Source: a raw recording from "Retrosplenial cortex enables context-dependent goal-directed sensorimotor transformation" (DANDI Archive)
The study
Thirsty head-fixed mice learn to lick for water within 1 s of a 3 ms single-whisker deflection, but only during one of two alternating background noises; licking after a tone is always rewarded. The study asks how context changes the flow of cortical activity from sensation to movement.

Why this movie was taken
It is one of many, from the controls with a calcium-insensitive marker, here GFP (mouse line inferred). Brightness changes reflect blood, movement or stray light, not calcium. The awake mouse's left dorsal cortex is imaged through the cleared skull by widefield, without resolving single cells. One grey panel shows dF/F minus each pixel's 25th percentile, -1.3% (black) to +4.7% (white), with no haemodynamic, motion or bleaching correction. Anterior is right, lateral up, midline along the bottom; the top right corner is outside the brain and can flicker. Approximate positions (% from left, top): whisker S1 (36,42), whisker M1/M2 (70,81), retrosplenial (43,90). Pixels are 27.8 µm (unclear whether before or after 2x enlargement). The 200 frames, each averaging 15 raw frames (0.15 s), span 0 to 29.85 s. Brown noise plays (whisker not rewarded); deflections come at 2.9, 11.1 and 21.3 s, with no lick response recorded. Other movements are not listed.

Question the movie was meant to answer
Without a calcium signal, does brightness change, where, and is any change timed to the whisker deflections?

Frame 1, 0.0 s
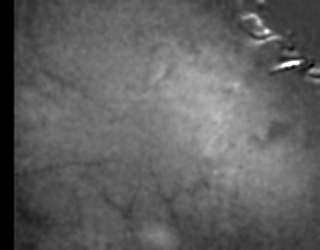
The system is the awake mouse's left dorsal cortex, where cells carry GFP and a dense mesh of pial and deeper vessels supplies them. A whisker deflection normally excites trigeminal afferents, then brainstem, thalamus and whisker S1, which sends signals on to whisker M1/M2. GFP cannot report that spiking because its fluorescence does not follow calcium. Haemoglobin, however, absorbs both excitation and emitted light, so vessel dilation and added blood volume should dim the cortex, and constriction or washout should brighten it. In other cortical studies, active neurons and astrocytes dilate nearby arterioles within about a second, and arousal or movement changes blood volume widely. The experiment asks how much of this non-calcium signal follows the whisker.

The first deflection is still 2.9 s away, so the present pattern cannot be evoked by it. Most of the cortex sits modestly above its own low baseline, most strongly in a broad territory anterior to whisker S1, with a smaller patch near retrosplenial cortex by the midline. Probably blood volume is relatively low there, though early, unbleached GFP could add to it. Branching vessels near the midline stand out darker than the parenchyma, consistent with a vascular contribution; paired bright-dark edges outside the brain suggest movement or stray light.

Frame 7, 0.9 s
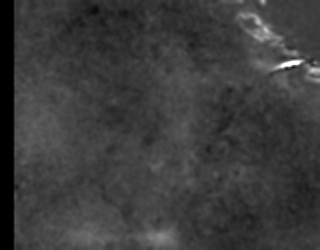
The cortex probably fills with blood over this interval: after a slight rise to about 0.2-0.3 s, its GFP signal falls almost everywhere by 0.9 s, as expected if arterioles dilate and added haemoglobin absorbs more light. The frontal territory, earlier the most elevated, loses most, while the patches beside the midline near retrosplenial cortex hold up better. That unevenness argues against a simple lamp change. Thin dark streaks emerge frontally, perhaps pial vessels, while the dark branches near the midline fade.

Whisker S1 dims with its neighbours rather than leading, and no deflection has been delivered, so this drop of roughly 2% is spontaneous. Structures outside the brain shift as the fall begins, so a movement or arousal change may accompany it, though stray light or brain motion could contribute. Rising and then falling this fast makes bleaching, which I suggested earlier, an unlikely main cause.

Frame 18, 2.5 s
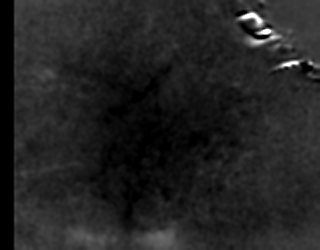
The cortex's blood content probably shifts between compartments here, first in large surface vessels, then across central tissue. After a wider dimming at 1.2 s that partly recovers, a branching vessel changes twice: its limbs and thick midline trunk turn bright at 1.35 s, then darken abruptly by 1.65 s. The layout suggests a vein draining toward the sagittal sinus. By 2.2 s it has largely faded.

The bright phase coincides with the largest shift of structures outside the brain and a darkened posterolateral corner, so the mouse probably moved. Compression or defocus of the vein during the movement, then refilling, would fit; in head-fixed mice even small body movements can raise intracranial pressure and alter venous outflow (PMC8802326). The dark phase outlasts the movement signs and has no matching bright edges, favouring added haemoglobin. No body movement is recorded here.

By 2.5 s a diffuse dark territory spans central cortex. Whisker S1 lies inside it, about 1% below its baseline and among the darkest areas, while the midline patches stay brighter. This still precedes the first deflection, so S1 can dim spontaneously.

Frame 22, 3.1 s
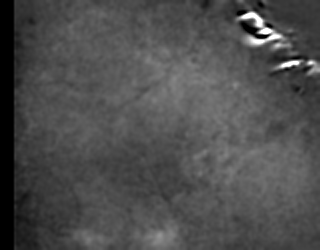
The cortex probably loses blood volume quickly here, so haemoglobin absorbs less light and GFP brightens by roughly 1.5-2% over much of the hemisphere. Central tissue stays dark until 2.7 s, begins recovering in the frame spanning the deflection (2.9 s), and brightens fastest by 3.1 s. Frontal and lateral cortex, including the whisker M1/M2 region, gains strongly, while medial central tissue lags. An oblique vessel running anterolaterally from near whisker S1 thins and fades but stays darker than its surroundings, as expected of blood in a pial vessel.

The timing fits the whisker, but the pattern does not clearly identify a sensory response: whisker S1 brightens with its neighbours, without a focal onset. A start within about 0.15 s is also early for arterioles, and stimulus-driven dilation should dim S1. The cortex swung this much before any deflection, so spontaneous recovery is plausible. Structures outside the brain shift only at 3.1 s, when S1 has already regained over 1%, so that movement did not start the rise, though it may have added to it. One trial cannot separate these.

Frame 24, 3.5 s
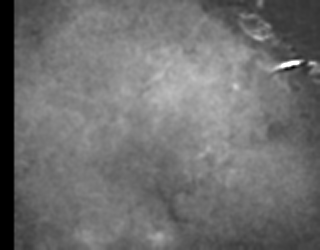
The cortex probably keeps losing blood volume here, raising GFP by about another 1% over most of the hemisphere. The gain is uneven: whisker M1/M2 has largely levelled off by 3.3 s, while posterior cortex catches up by 3.5 s. The strongest territory lies just anterior and lateral to whisker S1, which rises without a peak of its own.

The pial vessels behave differently from one another. Part of the oblique vessel near S1 turns from darker to brighter than its surroundings, as expected if it narrows or empties, although a slight brain shift could contribute. The curved vessel near the midline stays dark and stands out more, so it probably retains blood.

At 0.6 s after the deflection, local dilation should begin dimming S1, and no such dimming appears. Part of the displaced structure outside the brain abruptly returns toward its baseline appearance by 3.5 s while the cortex stays bright, so stray light from it is unlikely to be the main cause. A movement-linked vascular change remains possible.

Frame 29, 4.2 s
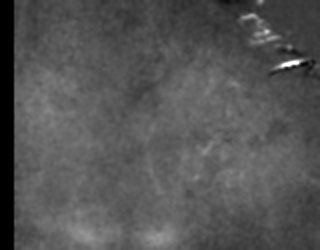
Blood volume probably returns to the cortex here, ending the bright phase. GFP stays high until about 3.8 s, then falls quickly through 4.2 s, by roughly 1-1.5% in the tissue anterior and lateral to whisker S1 that had risen most. Posterior cortex loses less, and the patches beside the midline barely change, so a uniform lamp change remains unlikely.

The oblique vessel near S1 reverses: its bright part fades and a thin dark line spreads into a broader dark streak by 4.1-4.2 s, as expected if it refills and nearby tissue gains blood. The curved midline vessel does the opposite, losing its dark contrast by 3.9 s, and a thin bright line appears lateral to it by 4.2 s. The vessels probably fill and empty out of step, although slight brain motion could create fine bright edges.

Dimming 1-1.3 s after the deflection suits sensory-evoked dilation, and the streak borders S1. However, the fall extends far laterally and frontally and resembles the spontaneous one before 0.9 s, so this trial cannot assign it to the whisker.

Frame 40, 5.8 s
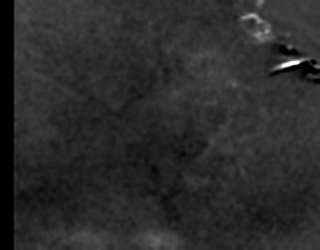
The cortex probably empties and refills with blood again, this time with no new deflection. After dimming slightly more to 4.5 s, GFP gains about 0.9% across the hemisphere and peaks at 4.95 s, most strongly in frontolateral cortex. It loses a third of that by 5.1 s, then falls to 5.8 s, roughly 2% below the peak, while the patches beside the midline remain relatively bright. The dark streak beside whisker S1 disappears with the rise, and thin dark vessels return there with the fall.

The midline vessel tree turns bright at the 4.95 s peak, then its trunk darkens by 5.1 s while the surrounding tissue is still bright. This presumed vein probably empties briefly and refills before the tissue does, as it seemed to between 1.35 and 1.65 s.

Structures outside the brain shift and the posterolateral corner darkens at 4.8 s, so the mouse probably moved. A movement-linked pressure change fits, though defocus or displacement may contribute. Such a rise 1.9 s after the whisker deflection weakens a specifically sensory explanation for the first.

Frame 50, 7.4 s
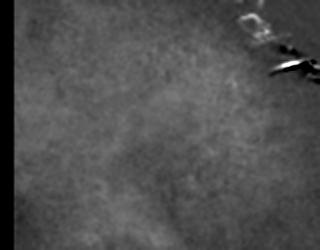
The cortex probably passes through venous congestion and then drains, with no whisker input. The oblique vessel beside whisker S1 and the central tissue darken by 6.2 s. At 6.3 s the branching vessel near the midline fills sharply down to its trunk, about 1% below its baseline, as added haemoglobin would produce. Frontolateral cortex then brightens from 6.5 s while this tree stays dark. By 7.4 s GFP is roughly 1% higher across most of the hemisphere, including S1, and the tree has nearly faded, so the presumed vein and its medial territory clear last.

Structures outside the brain shift strongly at 6.0 s, the posterolateral corner darkens and fine curved edges appear within the cortex, so the brain probably moved briefly about 0.3 s before the tree filled. The tree outlasts those edges, favouring real filling. A body movement raising venous pressure would fit.

A similar order, movement, dark vein, then broad brightening, ran from 1.35 to 3.1 s. Its recurrence without a deflection further weakens a sensory reading of that first rise.

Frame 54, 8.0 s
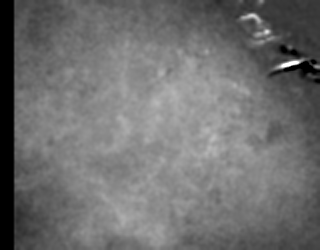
The cortex probably continues to lose blood volume here, and the drainage now reaches the medial central tissue that had been lagging. GFP rises by about another 1-1.3% over most of the hemisphere, slowly to 7.7 s and faster by 8.0 s. The central and medial territory, darkest at 7.4 s, gains most and nearly catches up with frontolateral cortex. The last dark limb of the presumed vein disappears into it, supporting the earlier reading that this drainage bed clears last. A small frontal patch, lateral to whisker M1/M2, brightens less and stands out dark, perhaps because a vessel there retains blood.

Structures outside the brain stay almost still, so a new movement or stray light is an unlikely cause. Venous recovery after the 6.2 s disturbance would fit, although arteriolar constriction could also lower blood volume.

Whisker S1 rises with its neighbours, about 5 s after the only deflection so far, so large broad brightening again occurs without whisker timing.

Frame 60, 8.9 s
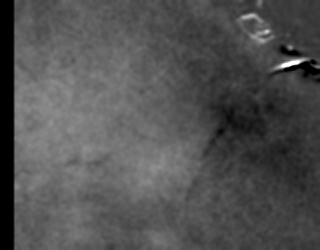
The frontal cortex probably refills with blood here, ending the bright phase. GFP first rises further to 8.2 s, most around and anterior to whisker S1. The frontal edge then dims from 8.4 s and the dimming spreads backward, so by 8.9 s the cortex lateral to whisker M1/M2 has lost roughly 2-3%, while posterior cortex loses closer to 1%. The small frontal patch that lagged at 8.0 s lies within this first-darkening territory.

The dark region has a sharp posterior border by 8.6 s, along which an oblique vessel darkens by 8.7-8.9 s. That suggests a regional vascular bed filling, by arteriolar dilation or venous backing-up, rather than a lamp change. The presumed midline vein again runs out of step, standing out dark at 8.1-8.4 s and fading by 8.7 s.

Structures outside the brain shift at 8.2 s and 8.6 s, so movement may contribute. This steep fall starts 5.5 s after the deflection and centres away from S1, so it is probably spontaneous, like the frontally strong one before 0.9 s.

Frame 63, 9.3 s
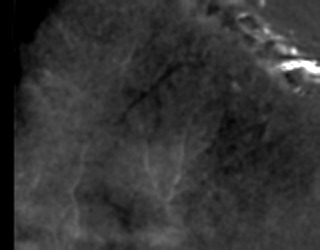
The refilling of the cortex probably spreads backward here, so GFP around whisker S1 and in posterior cortex drops by roughly 1%, mostly between 9.0 and 9.3 s, while the already dark frontal cortex changes little. An oblique vessel running anterolaterally from S1 emerges faintly at 9.0 s and darkens sharply by 9.3 s, as expected of a pial vessel gaining blood.

A branching vessel converging toward the midline, probably the presumed vein seen filling earlier, does the reverse. One limb brightens at 9.0 s, a second joins by 9.2 s, and both stay bright as the tissue dims, suggesting that it narrows or empties. A sideways brain shift could contribute, though matching dark edges are not obvious.

Structures outside the brain shift strongly at 9.0 s, before most of the dimming, so movement-driven venous pressure is plausible. The posterolateral corner turns black with a sharp border, more like shading or displacement than blood. S1 therefore darkens 1.8 s before the next deflection, without whisker input.

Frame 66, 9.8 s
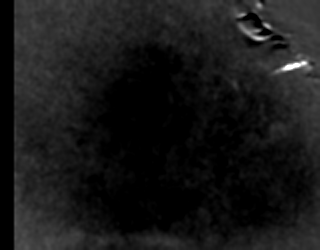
Central cortex probably fills with blood to its highest level so far, with whisker S1 inside the most affected territory. Its GFP drops by at least 1% and reaches the display floor by 9.8 s, hiding the full depth, while posterior cortex loses less and the midline strip stays brighter. The dimming grows steadily from two places: the oblique pial vessel beside S1, whose dark line broadens at 9.4 s and merges into dark tissue by 9.6 s, and a medial posterior patch. This spread from vessel to parenchyma suits arteriolar dilation following the 9.0 s disturbance. In other awake mice, even brief body movements drive robust blood-volume changes (PMC8802326), but no movement is recorded here.

The bright midline limbs vanish by 9.4 s, while the black posterolateral corner is recovering, so their brightness belonged to the disturbance. Since limbs of different orientation brightened together, with only some darker flanking tissue, simple sideways displacement is not enough; brief emptying or defocus of the vein fits better.

This S1-centred dimming resembles a sensory vascular response, yet the next deflection is 1.3 s away.

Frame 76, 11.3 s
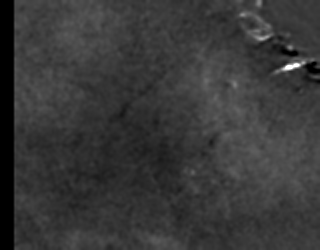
The cortex probably drains most of the blood that filled it by 9.8 s, so GFP recovers by at least 1% across central tissue and similarly in frontolateral cortex. Frontal and lateral territories clear first, mostly by 10.2 s, leaving a darker area from whisker S1 toward the midline that changes little from 10.5 to 10.9 s. The oblique pial vessel beside S1 re-emerges as the surrounding tissue clears, then fades by 11.3 s but stays darker than its neighbours, as expected if it still holds extra blood.

At 10.2 s structures outside the brain shift strongly, paired fine edges appear across the cortex and the midline limbs turn briefly bright again. The paired edges indicate some brain displacement; the bright limbs may add brief venous emptying or defocus.

The deflection at 11.1 s falls late in this recovery. Frontolateral and medial tissue had been rising slowly since about 10.7 s, whereas S1 had been level since 10.4 s. By 11.3 s S1 and central tissue brighten by roughly 0.3-0.4%, without a focal S1 peak. Continued drainage remains the simplest explanation, though a small whisker- or movement-linked contribution is possible.

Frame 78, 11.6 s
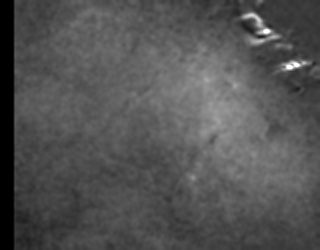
The cortex probably loses blood volume faster here, so less haemoglobin absorbs light and GFP rises by about 1% across much of the hemisphere in 0.3 s. Frontolateral cortex leads at 11.4 s; central and posterior tissue, including whisker S1, follows strongly by 11.6 s. The midline strip changes least. The oblique pial vessel beside S1 almost disappears, while a small frontal patch lateral to whisker M1/M2 stands out dark again, as at 8.0 s, perhaps because a vessel there retains blood.

This acceleration weakens my suggestion that slow continued drainage was enough. A broad rise has now followed both deflections within 0.5 s, so a startle or movement-linked vascular change is plausible. Structures outside the brain shift clearly only at 11.6 s, after the brightening is under way. Still, S1 has no peak of its own, local dilation should dim it, and similar rises occurred at 4.8 and 6.6-8.0 s without a deflection.

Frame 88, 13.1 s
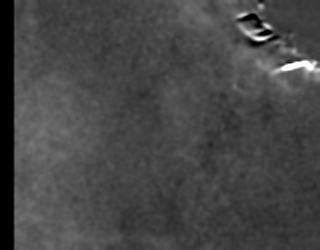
The cortex probably finishes emptying and then refills with blood. GFP rises about another 0.5-1% by 11.8 s, strongest in frontolateral cortex, and holds to about 12.1 s. The presumed midline vein darkens down to its trunk at this peak, then fades by 12.3 s, probably collecting blood while the tissue is pale, as at 5.1 s. GFP then falls, mostly between 12.1 and 12.6 s, by roughly 1.5-2% frontolaterally and 1% in whisker S1, while posterior cortex loses least.

At 12.8 s structures outside the brain shift strongly, the midline limbs turn bright and the posterolateral corner darkens, the same combination seen at 9.0-9.3 s, so the mouse probably moved. The limbs brighten along several directions without clear dark edges, which suggests brief venous emptying or defocus rather than sideways displacement. Most of the fall came earlier, so this movement did not start it.

Both deflections are now followed by a rise peaking within about 0.9 s and a fall by 1.3-1.5 s, which strengthens the case for whisker-linked timing, perhaps through arousal or movement. However, the fall centres frontolaterally rather than on S1, and a similar rise and fall ran from 4.5 to 5.8 s without a deflection.

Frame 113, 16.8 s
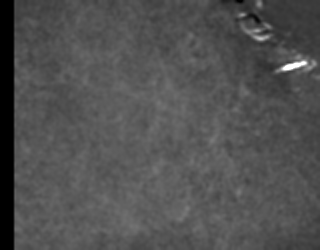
The cortex probably sheds blood volume gradually here, with smaller swings than before and no whisker input, while two movements disturb its veins. Central tissue, including whisker S1, ends about 0.5% brighter than at 13.1 s; posterior cortex ends slightly dimmer, so its lead disappears and most of the hemisphere is nearly even by 16.8 s.

At 13.8 s and again at 15.3 s the posterolateral corner darkens, structures outside the brain shift, and the midline vein tree turns bright to its trunk. The first time it turns dark by 14.1 s; the second time it loses its brightness by 15.5 s. Emptying then refilling under a movement-linked pressure pulse would fit, though defocus could contribute.

Frontolateral cortex brightens by 14.9 s and again from 15.3 to 15.9 s, while medial central tissue dips after 15.3 s. A thin oblique line in frontal cortex, probably a pial vessel, is bright from about 13.9 to 14.6 s, longer than the movement, so displacement alone is unlikely to explain it.

S1 brightens 2-5.7 s after the second deflection without leading its neighbours, which fits spontaneous vascular recovery better than a sensory response.

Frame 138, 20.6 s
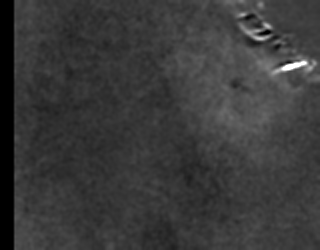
Blood volume probably redistributes between cortical territories here, with no whisker input. GFP first rises to about 1% at 17.1 s, with whisker S1 among the brightest areas, and falls by roughly 0.6-0.9% by 17.9 s. It then diverges: posterior cortex and S1 dim slightly from 18.6 s, while frontolateral cortex, lateral to whisker M1/M2, brightens to a peak at 19.8-20.0 s. Opposite changes in neighbouring territories argue for regional vascular control rather than a lamp change or bleaching.

The oblique pial vessel beside S1 is already brighter than its surroundings by 17.4-18.9 s and sharpens by 20.0 s. Structures outside the brain stay nearly still from 17.9 to 20.0 s, which favours narrowing or emptying over displacement. A compact patch just anterior to S1 darkens at 19.2-19.5 s and partly clears, so even a focal dip near S1 can be spontaneous.

At 20.1-20.3 s the posterolateral corner darkens and the midline vein turns bright, again suggesting movement. Frontolateral cortex then loses about 0.8%, mostly by 20.4 s. S1 is thus slightly dark 0.7 s before the third deflection, and a rise afterwards could be mere recovery.

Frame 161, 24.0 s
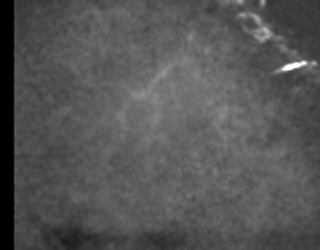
The cortex probably empties, refills and empties again, with only the first rise close to whisker input. By 21.8 s, 0.5 s after the deflection, GFP is about 0.3-0.6% higher across most of the hemisphere, reaching 0.5-1% by 22.1 s. Structures outside the brain stay still until 21.9 s, so displacement did not start this rise.

At 21.9-22.1 s and again at 22.7 s the posterolateral corner darkens and the midline vein turns bright, so two movements probably follow, the first at the peak and the second during the fall.

A faint brighter patch just anterior to whisker S1, around the bright oblique vessel, persists to 22.8 s as surrounding tissue dims. It could be uneven blood clearance; local dilation would darken it. All three deflections are now followed by a rise within about 0.5 s and a fall by 1.5 s, which keeps a whisker or arousal link open.

S1 is darkest at 23.4 s, then rebounds by nearly 2% by 24.0 s, and the hemisphere by about 1%, without a deflection. The oblique vessel brightens further, as if emptying. Dark midline patches, deepening from 21.3 s, sit where brighter patches lay in the first seconds; blood in veins or a slow focus change could explain that reversal.

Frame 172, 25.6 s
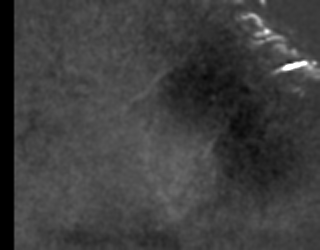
The frontolateral cortex probably refills with blood strongly here, while its neighbours fill much less. GFP peaks at 24.3 s around and anterior to whisker S1. Frontal dimming begins by 24.5-24.6 s and deepens through 25.6 s, by roughly 2% anterolateral to S1 and lateral to whisker M1/M2, while S1 loses about 1%. Medial central tissue stays brighter, and posterior cortex, after dimming to 25.2 s, partly recovers.

The dark territory gains a sharp posterior border and two lobes. The overall fall resembles those at 8.4-8.9 s and before 0.9 s, although its darkest spots differ, so the same frontolateral bed probably fills each time, perhaps through arteriolar dilation. The oblique pial vessel beside S1 stays bright but thins, consistent with a lasting loss of blood or a focus change.

Structures outside the brain shift at 25.1-25.4 s, when the midline vein turns bright and the posterolateral corner darkens. This probable movement comes about 0.6 s after the fall began, so it did not start it. The dimming begins 3.2 s after the deflection; at similar delays after the first two, frontolateral cortex was brightening or fluctuating, making this probably spontaneous.

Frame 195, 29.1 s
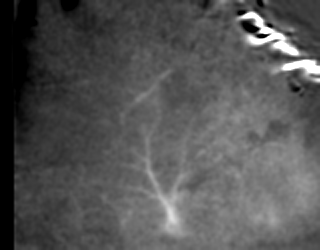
The frontolateral cortex probably drains, refills in one compact territory, then drains again, with no whisker input. Its dark bed persists to 26.3 s and largely clears by 26.9 s as central tissue brightens. At 27.3-27.5 s the midline vein turns bright, the posterolateral corner darkens and outside structures shift, so the mouse probably moved. A patch anterior and slightly lateral to whisker S1 darkens from 27.5 s, reaches the display floor by 27.9 s, and shrinks by 28.5 s. It lies in the lateral lobe of the 25.6 s territory and overlaps the smaller patch seen at 19.4 s, so one local arteriolar supply may dilate repeatedly; this one comes over 6 s after the deflection.

By 29.1 s frontal cortex, including whisker M1/M2, gains roughly 1%, and the lagging frontal patch stands out dark again. The midline vein brightens more than at any earlier time, from limbs to trunk, as outside structures shift and the posterolateral corner blackens. Movement probably accompanies this; limbs running in different directions brighten without clear dark edges, so emptying or a focus change is likelier than sideways displacement.

Large calcium-independent swings thus recur without deflections, and whisker S1 never clearly leads; the early rises after all three deflections remain suggestive only.

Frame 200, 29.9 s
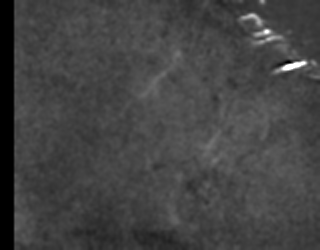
The cortex probably returns to a more even blood volume as the 29.1 s disturbance ends. The presumed midline vein loses most of its bright contrast by 29.3 s, just as the posterolateral corner recovers and structures outside the brain relax. Such an abrupt, shared reversal fits a brief movement that defocused the vein or squeezed blood from it through a pressure pulse.

Frontal tissue, including whisker M1/M2, falls more slowly, losing roughly 0.5-1% by 29.6 s, as expected if some blood returns, though part of its first drop may be movement. The oblique pial vessel beside whisker S1 stays bright throughout, so it does not simply follow the brief movement. The midline trunk also stays slightly brighter than its surroundings, whereas both vessels were neutral or dark in the first seconds; a lasting loss of surface blood or a slow focus change could explain this shared shift.

S1 changes little, more than 8 s after the last deflection. The recording thus ends with large calcium-independent changes established, but whisker timing unproven: three early rises are few against so many spontaneous swings.

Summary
In this cortex, GFP does not follow calcium, so spiking cannot directly brighten it. Blood absorbs excitation and emitted light (PMC12119086), so added blood should dim tissue and drainage should brighten it. The hemisphere probably filled and emptied repeatedly, changing GFP by about 1-3% within a second or so, and by over 4% around whisker S1 between 8.2 and 9.8 s. It dimmed by 0.9 s before any deflection, brightened from 2.9 to 3.5 s and dimmed by 4.5 s. It rose to 4.95 s, fell to 6.3 s, climbed to 8.2 s and was darkest at 9.8 s, central tissue most. It partly recovered by 10.4 s, rose to 11.8-12.1 s and dimmed by 12.6 s. Smaller swings followed to 20 s, when frontolateral cortex was bright and posterior cortex dim. Central dimming at 23.4 s, a rebound to 24.3 s and frontolateral dimming by 25.6 s came last. Brief movements probably recurred at 1.35, 4.8, 6.0, 9.0-9.3, 10.2, 12.8, 13.8, 15.3, 20.1, 21.9, 22.7, 25.2, 27.4 and 29.1 s, when structures outside the brain shifted, the posterolateral corner darkened and, nearly every time, the midline vein brightened.

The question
The movie answers partly. Brightness clearly changes without a calcium signal across most of the hemisphere, often most in frontolateral cortex; pial vessels and the presumed midline vein change too. Whisker timing remains unproven. Broad rises followed all three deflections within about 0.5 s (from 2.9, 11.1 and 21.4 s), with falls by about 1.5 s. Their mean exceeded that at about 98% of time-shifted deflection sets, but the first trial dominates it. The second rise began in frontal cortex before the deflection, and about seven of ten comparable rises had no deflection (4.5, 6.3, 9.8, 14.1, 23.1, 26.3 and 28.4 s). No strong movement sign preceded the three whisker-linked rises, so an overt startle is unsupported, though whisking or arousal is not excluded. S1 never clearly led: the rises were broad and strongest anterior to it, unlike the more focal early S1 rise in calcium recordings from other mice. S1-centred dimming at 9.8 s preceded a deflection. Blood, movement and stray light cannot be fully separated. Many aligned trials and no-whisker trials are needed.

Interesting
1. The presumed midline vein brightens at nearly every probable movement and often darkens 0.2-0.3 s later (1.65, 5.1, 6.3, 14.1 s). In another recording of this mouse it brightens around licking and, after the second lick trial, turns dark. Its limbs brighten in all directions, so pressure-driven emptying or defocus fits better than sideways displacement. Confidence is good for the link to movement, low for its cause. Body video, abdominal EMG and intracranial pressure recorded together would test this.

2. Frontolateral cortex dims in a similar broad pattern by 0.9, 8.9 and 25.6 s, twice with a sharp posterior border, and overlapping compact patches anterior to S1 dim at 19.4 and 27.9 s. These could be recurring arteriolar supply territories. Confidence is moderate; longer recordings mapped onto an arterial angiogram would show whether the borders recur.

3. The oblique vessel near S1 is dark at 9.3 s but bright at 29.9 s, and the whole surface-vessel tree brightens relative to tissue late in the movie, while two midline patches turn from bright to dark. I am confident of the reversal but not of its cause: lasting blood loss or slow focus drift. Motion registration, 530 nm reflectance and two-photon diameter measurements would separate these.

